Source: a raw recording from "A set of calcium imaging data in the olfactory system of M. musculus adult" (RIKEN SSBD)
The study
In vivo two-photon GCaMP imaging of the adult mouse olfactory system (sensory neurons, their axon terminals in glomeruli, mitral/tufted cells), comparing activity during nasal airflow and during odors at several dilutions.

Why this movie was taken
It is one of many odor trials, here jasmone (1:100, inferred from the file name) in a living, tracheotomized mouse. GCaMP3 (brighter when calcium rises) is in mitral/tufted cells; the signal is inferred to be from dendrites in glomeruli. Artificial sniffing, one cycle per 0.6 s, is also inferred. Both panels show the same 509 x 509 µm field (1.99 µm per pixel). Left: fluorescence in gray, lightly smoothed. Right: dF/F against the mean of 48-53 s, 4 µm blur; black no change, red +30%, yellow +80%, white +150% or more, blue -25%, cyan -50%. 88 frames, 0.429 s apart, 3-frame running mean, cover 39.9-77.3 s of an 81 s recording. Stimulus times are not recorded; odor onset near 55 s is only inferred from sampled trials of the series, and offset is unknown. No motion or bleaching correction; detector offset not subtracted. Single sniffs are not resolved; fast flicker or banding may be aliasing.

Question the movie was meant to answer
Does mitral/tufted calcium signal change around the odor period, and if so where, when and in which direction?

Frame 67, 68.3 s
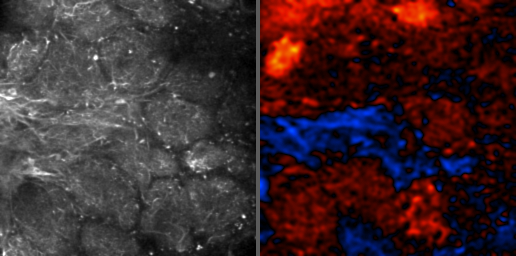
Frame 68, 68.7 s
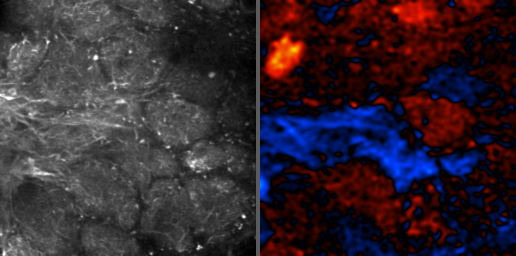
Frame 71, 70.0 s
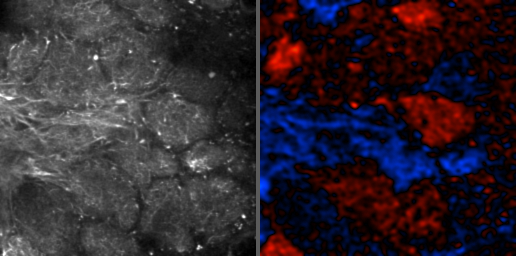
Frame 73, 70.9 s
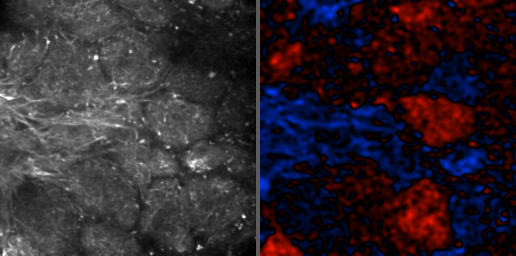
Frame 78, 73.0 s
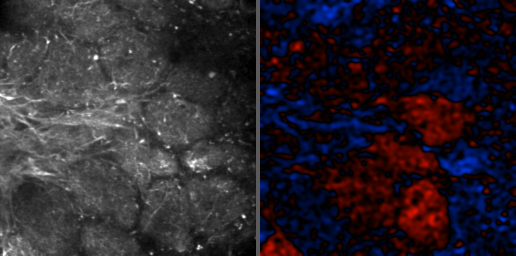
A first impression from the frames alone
Neighbouring glomeruli rebound with opposite sign after the odor response collapses. Seen: strongly excited bundle-end tufts cross to about 19% below reference by 69.1 s. The adjacent glomerulus, 3-5% below reference during the odor, rises to about +13% and holds. The boundary between them is sharp and the time courses differ: the bundle-end recovers by about 71.7 s, while the overshoot lasts longer. Per the notes, two repeat trials show the same. Inference: lingering interneuron inhibition paired with disinhibition, or receptor-specific changes in sensory release. The background does not explain it.

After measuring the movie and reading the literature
Neighboring smell units rebound oppositely when odor response ends
In three of three repeat trials in one mouse, when the response to jasmone collapses, one excited smell-processing unit dips below its resting level for about three and a half seconds while the mildly suppressed unit beside it rises above rest; only three of the eight excited units measured dip in this way.

What is missing comes first: there is no blank or other-odor trial, no record of valve or airflow, no focus control and no manipulation. Odor offset near 68 s is inferred from the collapse of the response. Cause and mechanism are untested.

What is seen is solid for one pair of glomeruli. Over frames 67-71 the excited bundle-end glomerulus changes by -19, -14 and -18%, and its mildly suppressed neighbor by +14, +11 and +11%, in three of three trials; no pre-odor window exceeds 4% and 2% respectively. Half-times agree within one frame. Both signs survive moving or shrinking the regions and changing the gamma.

It is not a rule for the field. Three of eight excited glomeruli dip below rest, each in three of three trials; the strongest one does not. One of two suppressed glomeruli overshoots. The bundle-end does not merely recover: it passes rest at 71.3-71.7 s and reaches +13 to +16%, so the opposition lasts about 3.5 s.

Some measurements weaken the reading. Subtracting the lift of a nearby glomerulus leaves only +5 to +7% of the neighbor's rise, still above its null. Fine contrast in the neighbor falls 13-22% at offset, against 3-4% in a static region, so the resting image is not simply scaled and local focus is not fully excluded; contrast mostly recovers while the rise persists.

Could processing make it? The three-frame mean blurs timing by about half a second, and the dF/F reference fixes what counts as zero, but the pre-odor traces are flat and absolute fluorescence moves in opposite directions. The excerpt stops at 77.3 s, so return to rest is not seen.

A 0.6 s sniff should alias to 0.285 cycles per frame, and that peak is there. It continues through the dip, arguing against halted or re-timed sniffing but not against a small flow change. The idea that resting sniff phase sets the rebound's sign fails significance by glomerulus (rho -0.43, p 0.10).

The best explanation is a real odor-OFF response in this pair (about 82%). Inhibition, intrinsic after-effects and sensory release cannot be told apart, and no influence between the two is shown. The nearest paper, PMC13066794, already reports anticorrelated OFF patterns, post-offset suppression and rebound in these dendrites. What is left is one adjacent example under imposed sniffing, in one field. The likely source paper was unreadable.

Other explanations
1. Airflow change rather than odor offset. Against: aliased sniff rhythm keeps frequency and similar amplitude in BE, BR, SUP and bundle. For: no stimulus or flow record, no blank; a valve-linked flow change is not excluded. About 9%.
2. Motion or focus. Against: subpixel shifts at different times per trial; mixed signs; SUP contrast mostly recovers while its rise persists. For: contrast falls 13-22% in SUP at offset, against 3-4% in a static region. About 6%.
3. Background lift or bleaching. Against: lift is positive, so it cannot make BE dip; SUP stays above its null after either subtraction at offset. It may supply up to about half of SUP's rise. As a full explanation about 2%.
4. Aliasing of sniffing: 1-3% ripples, too small and fast. Under 1%.
5. Sensory origin within the 'real' class. For: PMC8059884 reports suppressed M/T calcium nearly always with suppressed glutamate. Against, weakly: sniff-locked component persists in BE. About 35% of that class.
6. Signs set by resting sniff phase. For: tile rho -0.59/-0.63/-0.63, but tiles are spatially correlated. Against: ROI rho -0.43, p 0.10, n 16; -0.28, p 0.33 without BE and SUP; the -0.61 subset was chosen post hoc. Not established.

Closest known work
Nearest: PMC13066794 (opened; iScience 2026). Mitral/tufted dendrite GCaMP6f in mouse glomeruli: OFF patterns anticorrelated with ON (median angle 123.8 degrees); the discussion names suppression of glomeruli after odor offset and rebound excitation after suppression, and suggests release of odor-evoked inhibition. Same: cells, compartment, both signs. Differs: awake, passive 5 s odors. Left as new: one side-by-side pair under imposed sniffing, with BE going up, below rest, then above rest; I did not see these in the parts read.
PMC8059884 (opened): suppressed M/T calcium mostly with suppressed glutamate; bears on mechanism.
PMC3578271 (opened): OFF responses in juxtaglomerular cells.
PMC6397952 (opened): M/T units selective for concentration decrements; no glomerular pair.
PMC8127944 (opened): cites rebound after inhibition in tufted cells.
PMC3610170 (opened): offset responses in awake mice can come from sniff bursts.
PMC7378796 (opened): sniff-locked baseline in OSNs and M/T cells.
PMC4585128 (opened): habituation; no match for undershoot or offset terms.

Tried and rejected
- Subpixel in-plane motion as cause.
- Offset change proportional to odor response: tile rho -0.06 to 0.00, ROI rho 0.07.
- 'All excited glomeruli dip, all suppressed ones overshoot': 3 of 8 and 1 of 2.
- Sniff arrest or rate change.
- Sniff phase as the rule for sign: not significant by ROI.
- My earlier sharpness proxy was computed after subpixel interpolation, which blurs; replaced by raw-frame contrast.
- Colour panel agrees in sign but derives from the same data, so is not independent evidence.
- Phase across distant scan rows was not interpreted. First and last frames carry sniff ripple and were not used.

